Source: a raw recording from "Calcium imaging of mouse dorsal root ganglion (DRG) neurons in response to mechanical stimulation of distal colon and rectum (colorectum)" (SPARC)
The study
The authors keep mouse DRGs connected to the colorectum ex vivo, stimulate the gut mechanically and chemically, and image sensory neurons across spinal levels to learn which respond and where they lie.

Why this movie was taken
It is one of many recordings covering ganglia, animals and stimuli, not chosen for what it shows. It films the L5 ganglion of a male mouse (20.7 weeks, zymosan group). "Lyr2" probably means a second focal layer. The file name indicates mucosal shear, fluid flow along the colorectal lining; onset times are not recorded. VGLUT2 sensory neurons express GCaMP6f (brighter when calcium rises); only a small share of a ganglion's neurons serve the colon. Widefield. Top: fluorescence as deposited, reduced in size. Bottom: same field, aligned, each spot's rise over its baseline relative to its surroundings (black none, white 4%), lightly smoothed; it hides field-wide changes, and movement, focus shifts or debris can light it up. Rings or crescents there when tissue shifts are probably dust. 175 frames, labelled 0 to 34.8 s, one kept in 12, so brief events can be missed. Scale is not recorded, and the record's frame rate does not fit this file.

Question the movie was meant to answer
Do any neurons in this ganglion change their calcium signal during colorectal mucosal shear, and if so which, when and for how long?

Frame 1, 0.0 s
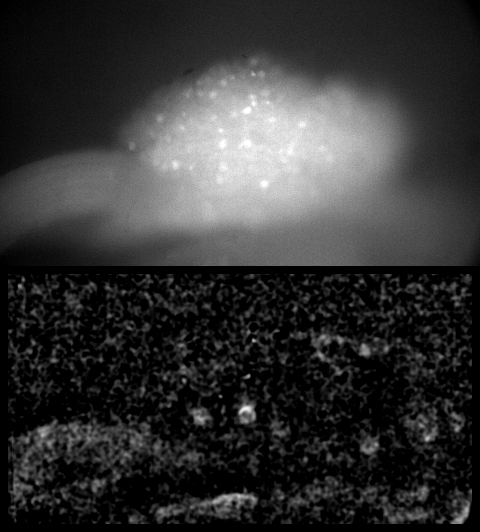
This dorsal root ganglion holds the cell bodies of sensory neurons, each sending one axon branch to the periphery and another to the spinal cord. A few of those in L5 supply the colorectum, while most serve other tissues such as skin and muscle. When flow shears the mucosa, mechanosensitive endings there may depolarise and fire. Spikes reaching the cell body open voltage-gated calcium channels, and GCaMP6f in VGLUT2 neurons reports the calcium entry as brightening that outlasts the spikes. Zymosan is commonly used to inflame the colon and sensitise its afferents, but one recording cannot show that effect.

Several dozen neurons stand out as compact bright bodies over the haze of deeper, unfocused cells, and a nerve or root trunk leaves one end of the ganglion. Resting brightness mixes GCaMP expression, depth and calcium, so the brightest cells need not be firing. Against baseline, two round patches lie raised in the mid-ganglion, one of them overlapping a neuron with an uneven crescent. Both are about twice as wide as a compact soma, and fixed marks of that size turn up in other recordings made with the same optics, so they are probably offsets rather than calcium. The diffuse signal along the trunk and tissue edge follows no single axon or soma, so background light, bleaching or a shift explains it better than firing. No response can yet be assigned to shear.

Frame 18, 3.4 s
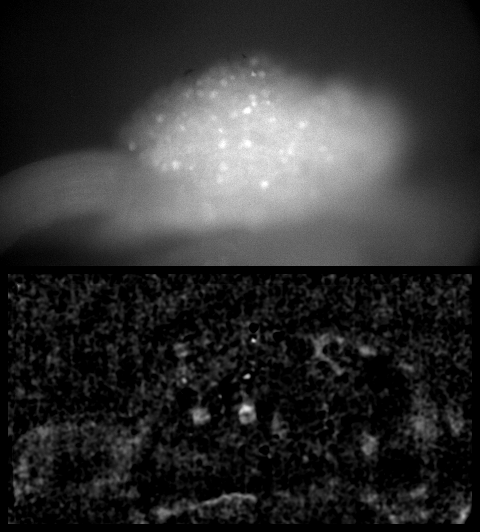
No neuron shows a clear calcium onset over this interval. The two mid-ganglion patches stay modestly above baseline, with no rise, peak or decay. After a brief burst, calcium clearance usually lowers a GCaMP6f signal within seconds, so a plateau would need sustained firing or slow clearance. The patches are broader than the soma that one of them overlaps, and neither picks out a cell in the fluorescence, so a stable offset from a mark in the optics is more likely.

Bright points on a few compact neurons, with dark spots beside some, fit slight displacement better than calcium entry. Faint patches toward the trunk side are scarcely above the flicker. The trunk's diffuse signal holds until 3.0 s and then drops abruptly, but so does the empty bath around the tissue: by 3.4 s the bath and the trunk have each lost about a tenth of their brightness and the ganglion's core only 3%. A layer of background light over the whole field has dimmed, so the trunk's loss says nothing about its axons. A shear response still cannot be assigned.

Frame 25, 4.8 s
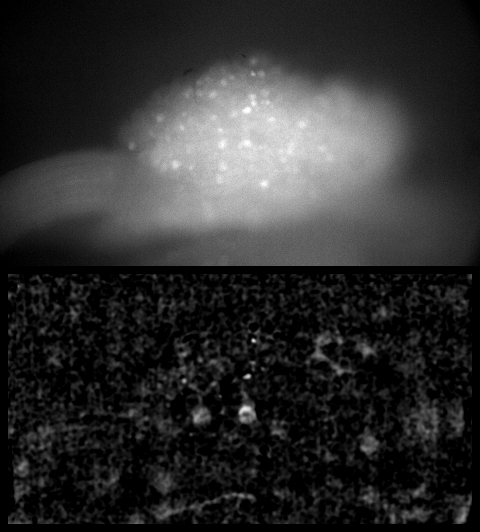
No neuron begins a clear calcium response in this interval, so the ganglion still gives no sign of shear-driven firing. The two mid-ganglion patches hold nearly the same level throughout, with neither a fresh rise nor a decay. The one that overlaps a neuron remains a crescent along one edge, whereas calcium entering through the soma membrane would be expected to brighten most of the cell body within a fraction of a second. That unevenness, together with steadiness, favours a fixed offset. A similar steady patch toward the far end also lacks a distinct cell body.

The trunk's diffuse signal falls into the background by about 4 s while these spots persist. The empty bath dims alongside it, by about 17% against 15% for the trunk and 5% for the ganglion's core, and all three level off together near 4.4 s. A field-wide loss of background light therefore accounts for the change, with no need for bleaching or for calcium leaving the axons. Dimming of that kind could still hide a small axonal change, so the trunk gives no evidence either way.

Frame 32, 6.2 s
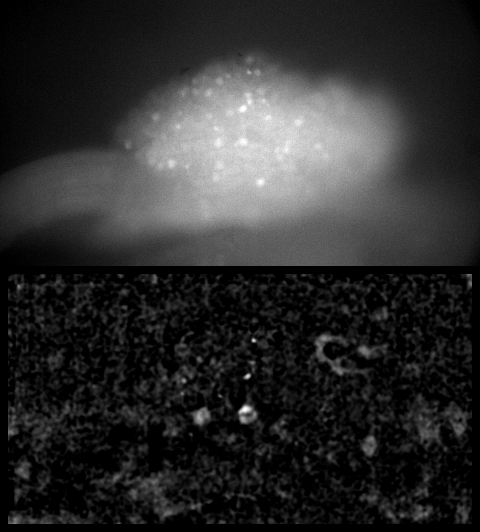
The trunk and the adjoining base of the ganglion appear to have moved abruptly, and no neuron shows a separable calcium response. Between 5.2 and 5.6 s, a dark area opens at their junction, with a bright patch below it and a bright rim along the trunk. All three fade together and are nearly gone by 6.2 s. This paired gain and loss across tissue borders fits a tug or tilt, since firing would brighten individual cell bodies without darkening their neighbours. Two small spots among the trunk-side neurons brighten at 5.4 to 5.6 s, while the outermost neuron of that end blurs at 5.4 and again at 5.8 s. Opposite changes in close neighbours suggest rocking through focus, though a short calcium rise is possible. Shear flow might have pulled on the attached nerve, but nothing here identifies the cause.

The neurons shift together toward the trunk mainly between 6.0 and 6.2 s, by about a third of a cell width. The two mid-ganglion patches keep their level, as expected for broad fixed marks, which are too wide for so small a shift to uncover. No neuron shows a new onset.

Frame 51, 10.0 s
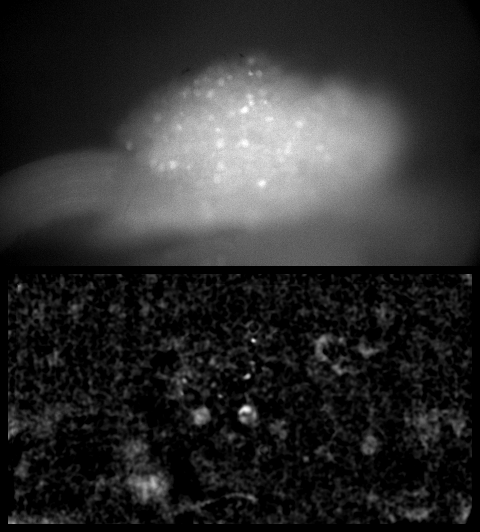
The ganglion still shows no neuron starting a calcium response, but it springs partway back from its first small pull. At 9.6 s the somas jump together by nearly half a cell width, away from the trunk and free edge, after holding a displaced position since 6.2 s. The tissue at its trunk-side base is disturbed around this movement. A broad patch beside the trunk junction brightens at 6.8 s and is nearly gone by 7.4 s. It returns from 9.6 s with the jump and is larger at 9.8 to 10.0 s, with a darkened strip next to it. It has no compact cell body, and it lies close to where the earlier tug showed, so repeated small tilts or pulls explain it better than firing. The irregular spacing suggests intermittent pulling, perhaps from flow or colorectal movement passed along the attached nerve, but the movie cannot tell which.

The two mid-ganglion patches stay raised without a fresh onset or decay, as do the small bright points above them. The movements so far are much smaller than the patches, so they do not separate the tissue from a fixed mark. Nothing links any of these signals to shear.

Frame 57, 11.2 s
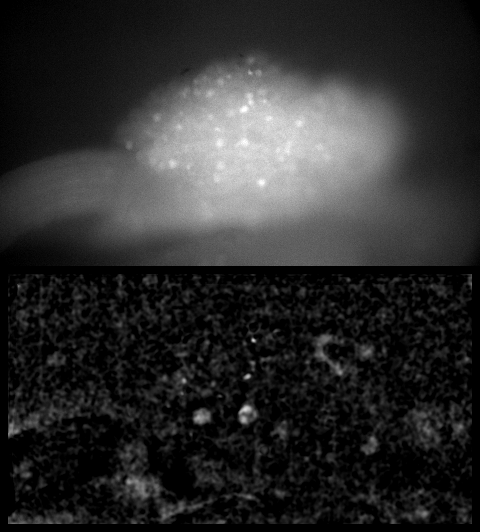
The trunk-side end of the ganglion is probably being tugged again, and this time a cluster of neurons there brightens with it. At 10.2 s several adjacent cell bodies rise together, strongest along their lower edges. By 10.4 s a bright streak beside a dark gap opens at the trunk junction, and the outermost neuron of that end blurs until 10.6 s. The cluster is fading at 10.6 s and nearly gone by 10.8 s, and the streak follows, while the basal patch dims and then partly returns at 11.2 s.

Shared nerve input could make neighbouring neurons fire together, but colon afferents are sparse and GCaMP6f should fill each soma. The partial outlines, the paired dark tissue, the blurring neighbour and the similar spots during the earlier tug favour movement in and out of focus. A brief response hidden beneath that movement cannot be excluded.

The two mid-ganglion patches stay at their earlier level through this disturbance, so neither gives a new calcium onset that could be linked to shear.

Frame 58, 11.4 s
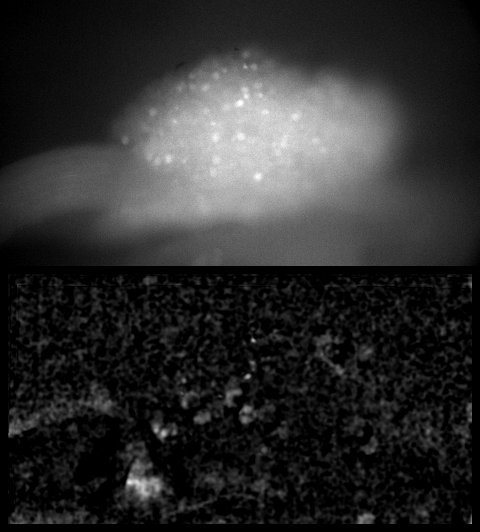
The whole ganglion is abruptly displaced in this interval, by roughly the width of a neuron, and no cell shows a calcium response separable from that movement. The compact cell bodies shift together toward the trunk side and the ganglion's free edge. At the same moment the trunk-side cluster brightens again along its lower edges, the basal patch strengthens beside dark tissue, and the trunk rim brightens near the junction. This repeats the 10.2 s pattern, which fits another pull through the attached nerve, perhaps from flow or gut movement, better than synchronous firing. New partial crescents beside the mid-ganglion patches probably share that cause.

The two mid-ganglion patches dim together within this one step, as do similar patches toward the far end. Independent neurons would rarely lose calcium in unison with a tissue shift. Tissue sliding under fixed marks would do exactly this, which supports reading the patches as offsets and not as tonic firing. A shear response remains undetected, and a small one could be masked here.

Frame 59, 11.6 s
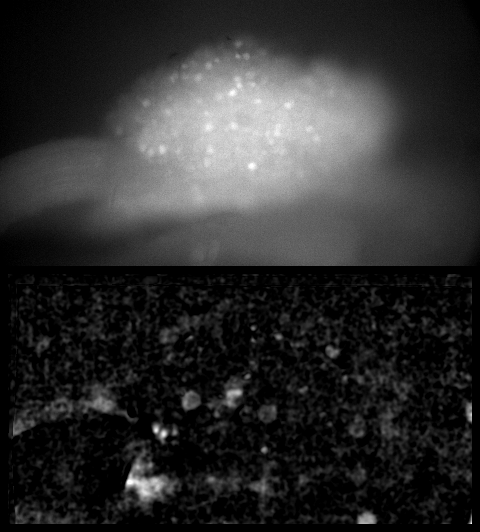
The ganglion keeps travelling in the direction of the earlier pull, by a further one and a half neuron widths, and no neuron shows a calcium rise that can be separated from this movement. In two steps it has moved about two and a half cell widths. The compact somas keep their arrangement and similar raw brightness, while the trunk moves only about 70% as far. That mismatch probably bends the junction, where the basal patch and its neighbouring dark tissue strengthen.

The trunk-side cluster now resolves into separate compact spots, matching neighbouring cell bodies better than the earlier partial outlines did. Co-firing is therefore possible, but the outermost neuron beside them blurs at the same moment, and the spots sit beside the deforming junction, so a change of focus remains likelier.

The raised patch that overlapped the mid-ganglion neuron has nearly vanished, while smooth discs and rings appear beside it without newly bright somas. The new discs lie where fixed marks shaded the tissue before the move, and the old patches lie where those marks now fall, so neither set is neuronal activity. Small spots also come up together beside the apex and on the far-end shoulder. Shear may drive the pull, but no afferent response is established.

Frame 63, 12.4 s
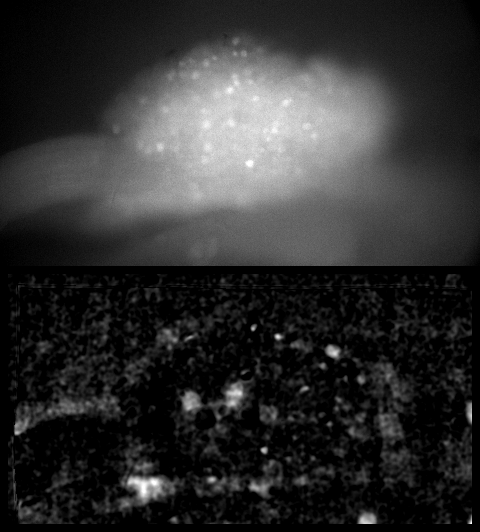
The trunk-side neurons lose their brief brightening, and the ganglion probably tilts rather than ending a burst of firing. The cluster holds at 11.8 s, dims at 12.0 s, is nearly gone by 12.2 s and is lost by 12.4 s. Lateral position hardly changes until 12.2 s, so sideways misalignment alone does not explain the fade. The cells also look dimmer or softer in the fluorescence, and by 12.4 s a neuron farther up that flank has dimmed too, which fits this end leaving focus. The far end does the opposite: its cell bodies have gained roughly 15% in local contrast since before the large displacement. Calcium clearance after a shared burst remains possible, but the cells fade together as the strained junction patch shrinks.

Between 12.2 and 12.4 s the somas shift together again, by less than a cell width, still toward the trunk and free edge. The spots that came up with the large displacement keep strengthening together: on the brightest neuron, on two neurons at the apex and on the shoulder. Such simultaneous gains in separate cells fit refocusing and new position better than firing. The mid-ganglion discs also strengthen without matching new somas. No shear response is established.

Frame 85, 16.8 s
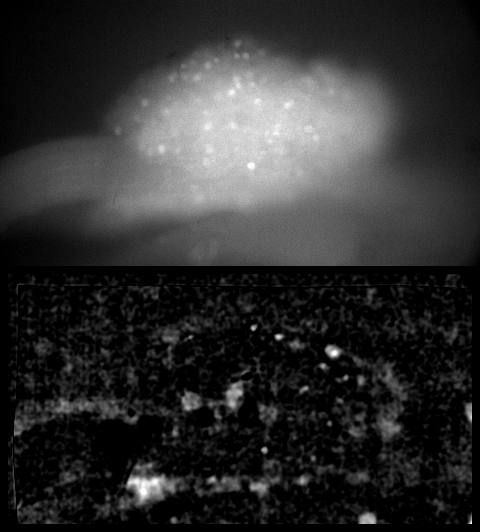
The ganglion reaches the end of its pull near 13.2 s and then eases partway back while the trunk junction keeps flexing, and no neuron shows a separable calcium onset. The somas end slightly back from the trunk and free edge, by less than a cell width. A smaller second pull at 15.4 to 15.8 s briefly interrupts the return. The flank neuron that had dimmed by 12.4 s looks distinct again in the fluorescence without a matching rise over baseline. That supports my reading that this end had left focus, rather than that its neurons had stopped firing.

At the junction, dark tissue spreads toward the trunk as a patch on the trunk's edge builds from about 14.0 s, peaks at 15.6 to 16.0 s and fades by 16.8 s, so its peak accompanies the second pull. Axon calcium could rise there, but that timing, the paired loss and the lack of a responding soma favour bending and relaxation.

The mid-ganglion discs, the apex spots, the brightest neuron's small spot and a stronger spot near the far-end shoulder all persist for over 4 s with no decay. The shoulder spot matches no obvious soma and lies where a fixed mark sat before the displacement, so it is an offset and not sustained firing. Shear remains without an identifiable responder.

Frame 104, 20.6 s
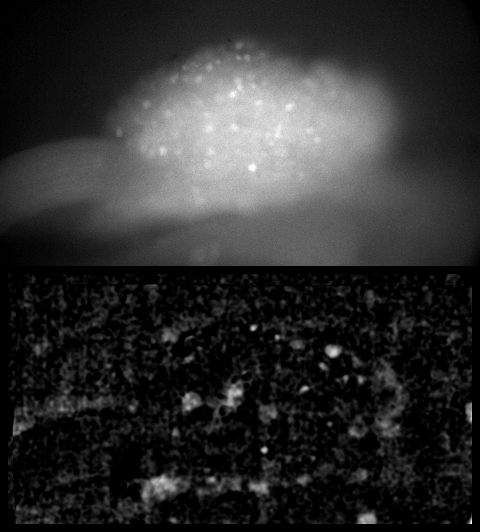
The ganglion continues to ease back from its pull while its trunk junction relaxes unevenly, and no neuron shows a separable calcium onset. The somas end a fraction of a cell width farther from the trunk and free edge, keeping their arrangement. The dark junction tissue and the bright basal patch beside it hold until about 18.0 s, shrink together by 18.8 s, partly return at 19.2 to 19.4 s, then subside to a weaker level by 20.6 s. Gain and loss rising and falling together suggest repeated small flexing on top of a slow recovery, perhaps from gut movement or flow transmitted through the nerve. Calcium entry alone would not explain the paired darkening.

One dim neuron beside the apex changes alone. Its spot, raised since the large displacement, loses nearly half its strength between 20.0 and 20.6 s, while its apex neighbour, the shoulder spot, the brightest neuron's small spot and the mid-ganglion discs barely change. The ganglion hardly moves then, so a fall in that cell's calcium is possible, but a small local tilt or a passing particle at this thin edge would look the same. Nothing ties it to shear.

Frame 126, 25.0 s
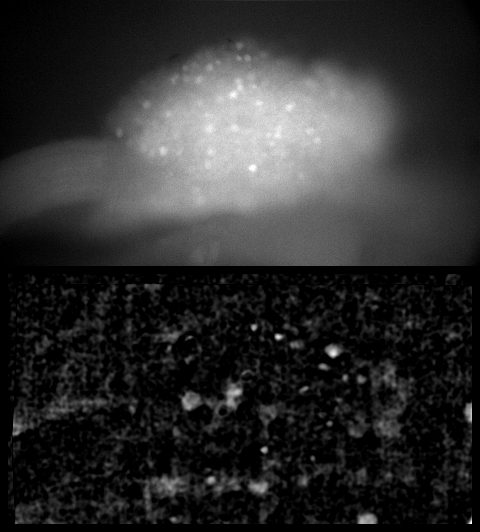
One dim neuron beside the ganglion's apex regains the brightness it had lost, and it does so without its neighbours. Its spot, weak since about 20.4 s, recovers between 22.0 and 22.6 s and then stays level through 25.0 s. The recovery is about 2.5% relative to its surroundings and returns the cell only to the level it held up to 20.0 s. It is therefore not a fresh rise from rest. Other cell bodies change by less than 1% over the same time, and the somas move by only a small fraction of a cell width, so a shared tug does not explain it. A lapse and return of steady firing is possible. A local tilt or something drifting across this thin edge is at least as likely, because the raised level itself came with the large displacement. It cannot be assigned to shear.

The trunk junction meanwhile keeps relaxing: the basal patch weakens markedly by 24.2 s and the dark tissue beside it fills in, while the somas barely move. The mid-ganglion discs, shoulder spot and brightest neuron's spot remain nearly unchanged, consistent with a lasting offset.

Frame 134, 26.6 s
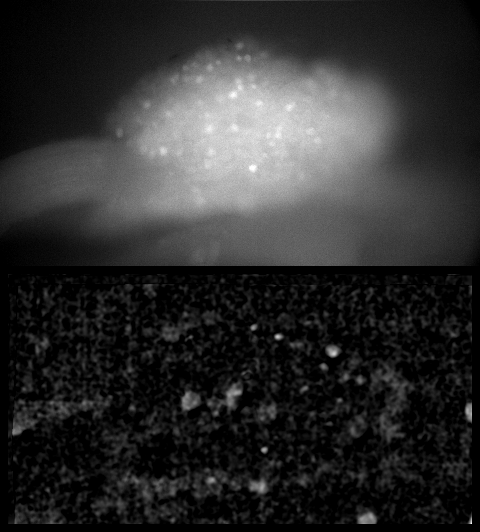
No neuron starts a clear calcium response over this interval, and the neuron beside the apex gains no support as a responder. Its spot stays at the recovered level with no second rise. At 26.6 s the spot, its apex neighbour, the shoulder spot and the mid-ganglion discs all look a little weaker over baseline, but that view is averaged over neighbouring frames. In the unaveraged fluorescence none of them has dimmed by then and the somas have not moved, so this is no calcium clearance and gives no evidence of a tilt.

The ganglion itself is nearly still, keeping its displaced position to within a small fraction of a cell width. The basal patch along its lower border remains weak compared with its strength at 18.0 s, which fits tissue that has largely finished relaxing under a steady pull. The brightest neuron's small spot remains, still without an onset of its own. Several seconds of steady signal in otherwise unrelated cells again suggest position and focus rather than firing, and nothing links them to shear.

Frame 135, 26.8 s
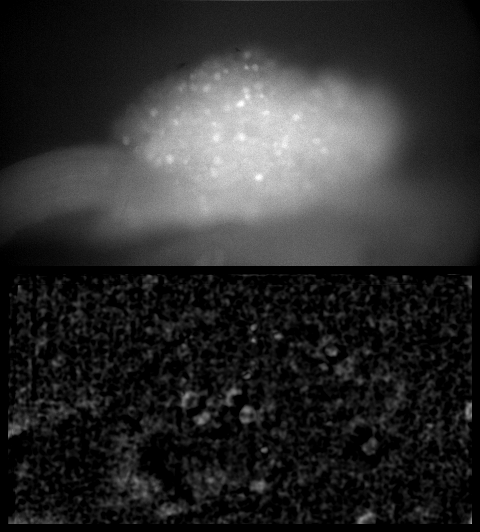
The ganglion springs back abruptly, by nearly one and a half neuron widths away from both the trunk and its free edge, and no cell shows a calcium onset separable from this recoil. The somas keep their arrangement while the trunk moves less, and a dark area with a neighbouring bright patch returns at the ganglion's base, as expected if the junction bends again. Sudden release of tension through the attached nerve is probable, although its source is not visible.

The spot beside the apex weakens sharply in the same step, as do its apex neighbour, the shoulder spot and the displaced mid-ganglion discs. That shared loss makes a sustained calcium response in the apex cell less likely. The discs seen before the 11.4 s displacement return in their old places. One overlaps the mid-ganglion neuron, but it is wider than the soma, and reappearance with the old tissue position is what fixed marks in the optics would produce. A small response could still be masked, and no shear responder is established.

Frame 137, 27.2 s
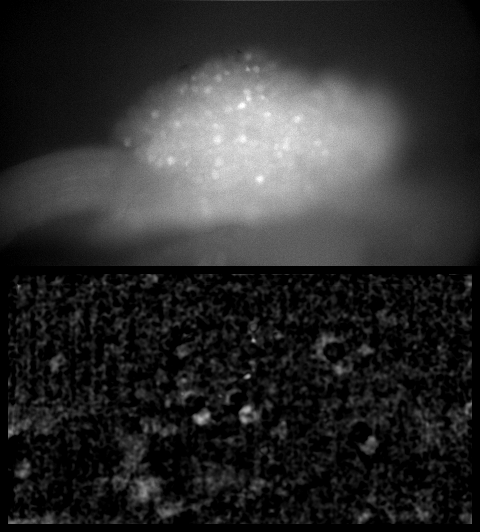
The ganglion keeps recoiling after the abrupt release, but more slowly, and no neuron shows a calcium rise separable from that movement. The somas drift together a further fraction of a cell width away from the trunk and free edge, with little change in raw brightness. This fits elastic tissue settling once tension on the nerve has fallen.

The spot beside the apex has lost more than half its plateau by 27.0 to 27.2 s, and the brightest neuron's small spot, held for over 14 s, falls to its level before the pull. Their joint loss during recoil makes sustained firing unlikely in either cell. Meanwhile the two mid-ganglion discs strengthen and the shoulder spot gives way to a partial ring around dark tissue, as expected when tissue slides back under fixed marks.

A neuron below the apex regains the sharp streak it had before the displacement. The streak is narrower than the soma, so an edge shift is likelier than calcium entry. No shear responder is established.

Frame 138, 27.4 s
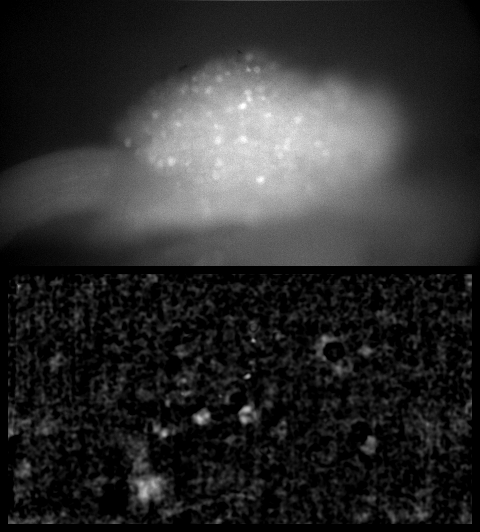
The ganglion is still settling, and its trunk-side end probably tilts back toward focus, which could account for two neighbouring neurons there appearing brighter. Their compact spots emerge from a faint band within this one step and match dim somas beside the bright trunk-side cell. That abrupt onset and near-cellular shape also fit calcium entry after a short burst. However, these cells belong to the cluster that brightened during the earlier tugs, and somas across the flank look crisper in the fluorescence at the same moment. The somas also move slightly farther from the trunk, while the basal patch strengthens beside darkened tissue, so the junction is bending again.

The two mid-ganglion discs hold their level, and the shoulder's dark centre and partial ring become clearer, as expected for an offset from displacement. The trunk-side pair remains only a weak candidate, and a rise that outlasts the tissue's settling would strengthen it. Nothing links it to shear.

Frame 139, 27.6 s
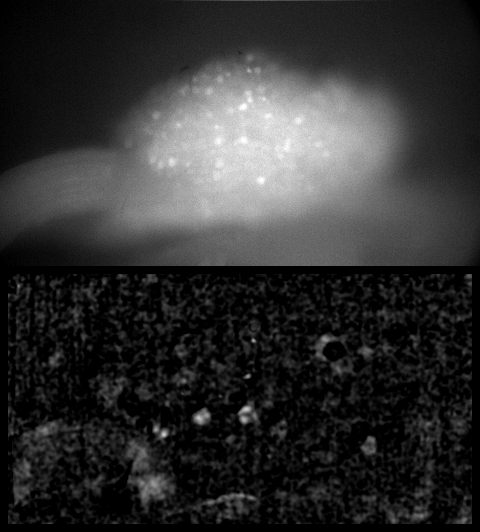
The trunk-side end of the ganglion is probably still rocking through focus, and no neuron shows a calcium onset separable from that movement. The outermost trunk-side neuron blurs sharply in the fluorescence, losing about 12% against its surroundings and leaving a dark area in its place over baseline, probably as it tips out of focus. My suggestion that this whole end was returning to focus was therefore too simple. A narrow dark gap sharpens at the junction, and the somas drift only slightly farther from the trunk and free edge.

The trunk's diffuse signal rises across its width within this one step, and a thin rim brightens along the ganglion's lower border. Many axons firing together could raise trunk calcium, but the empty bath brightens at the same moment by about a tenth, as does the trunk, and the ganglion's core by 4%. The background light lost after 3.0 s is coming back over the whole field, so the trunk's rise is no sign of axonal firing.

The neighbouring pair stays raised and slightly clearer. That persistence is compatible with calcium, but 0.2 s during ongoing movement cannot separate firing from focus, or link it to shear. The mid-ganglion discs and shoulder ring barely change.

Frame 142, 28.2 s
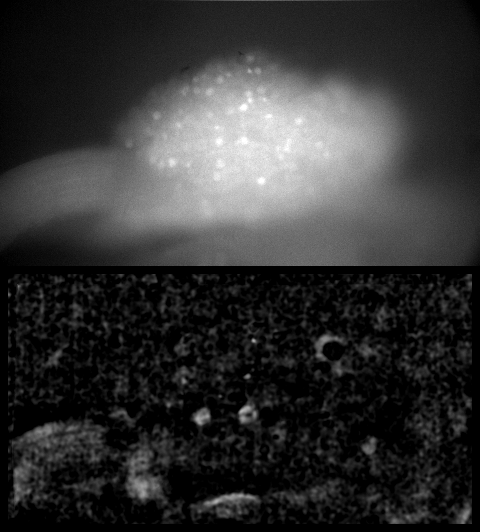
The trunk-side end of the ganglion is probably still rocking after its recoil, and the neighbouring pair of neurons there loses its rise. Both weaken at 27.8 and 28.0 s and are gone by 28.2 s. A fade over about half a second could be calcium clearance after a short burst. However, the outermost trunk-side neuron, blurred at 27.6 s, is sharp again at 27.8 s and blurs once more at 28.0 to 28.2 s. Calcium leaving a cell would not make it lose and regain its outline within 0.2 s. A close neighbour passing repeatedly through focus makes the pair's rise a weaker candidate, and that rise did not outlast the settling.

The trunk's signal strengthens broadly, most along its upper margin, and the ganglion's lower rim thickens. The empty bath brightens by a similar proportion and reaches almost its starting level by 27.8 s, so returning background light explains most of this without axonal calcium. The dark gap at the junction fills in as the base flattens. The mid-ganglion discs and shoulder ring hold steady. No shear responder is established.

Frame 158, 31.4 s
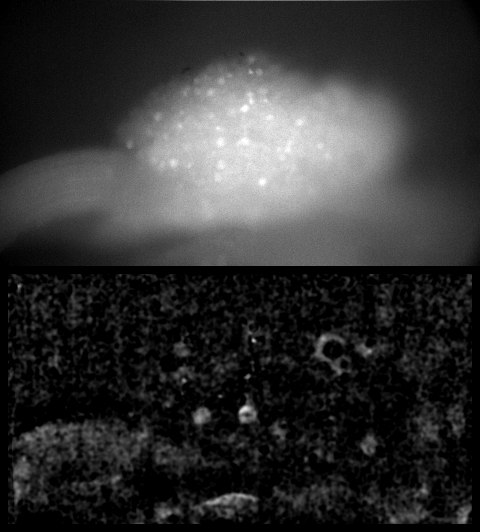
The ganglion comes to rest after its recoil, and no neuron starts a calcium response. The basal patch and dark gap at the trunk junction are gone by 28.8 s. After that the junction barely changes, so its bending has probably ended. The somas finish only slightly farther from the trunk and free edge, and the outermost trunk-side neuron now stays sharp. The neighbouring pair does not brighten again, so its brief rise remains confined to the period of movement.

The trunk's diffuse signal now reaches the junction and holds a plateau from 28.8 to 31.4 s. The empty bath holds nearly the same brightness it had before 3.0 s, so the plateau follows the background light of the whole field. Sustained axonal firing is not needed to explain it, and a return of this kind also rules out bleaching as the cause of the trunk's early fade.

The mid-ganglion discs and shoulder ring also hold steady. With movement small, a cell brightening by 3% against its surroundings should have stood out if it lasted more than a few tenths of a second, yet no shear responder appears.

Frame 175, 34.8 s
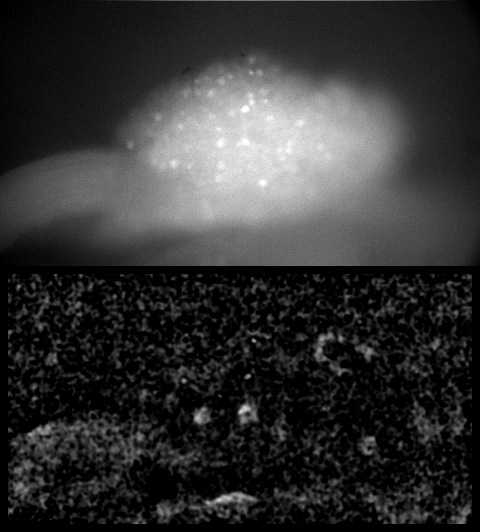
The ganglion stays at rest to the end of the recording, and no neuron starts a calcium response. The somas hold their positions to within a small fraction of a cell width, and the trunk junction no longer bends. The mid-ganglion discs persist, as fixed marks would with the tissue back near its starting place, and the trunk keeps its plateau along with the background light. The pinpoint at the edge of a very bright neuron below the apex is much narrower than its soma and shows no onset. The shoulder ring and trunk look more broken at 34.8 s, but the grain rises across the whole field at once, so this is not calcium clearing.

Over the whole movie, then, no neuron can be called a shear responder. The apex cell and the trunk-side pair came closest, but both signals were lost as the tissue moved. That does not show that these neurons are insensitive to shear: colon afferents are sparse, shear onset is unknown, and movement or skipped frames could hide a brief response.

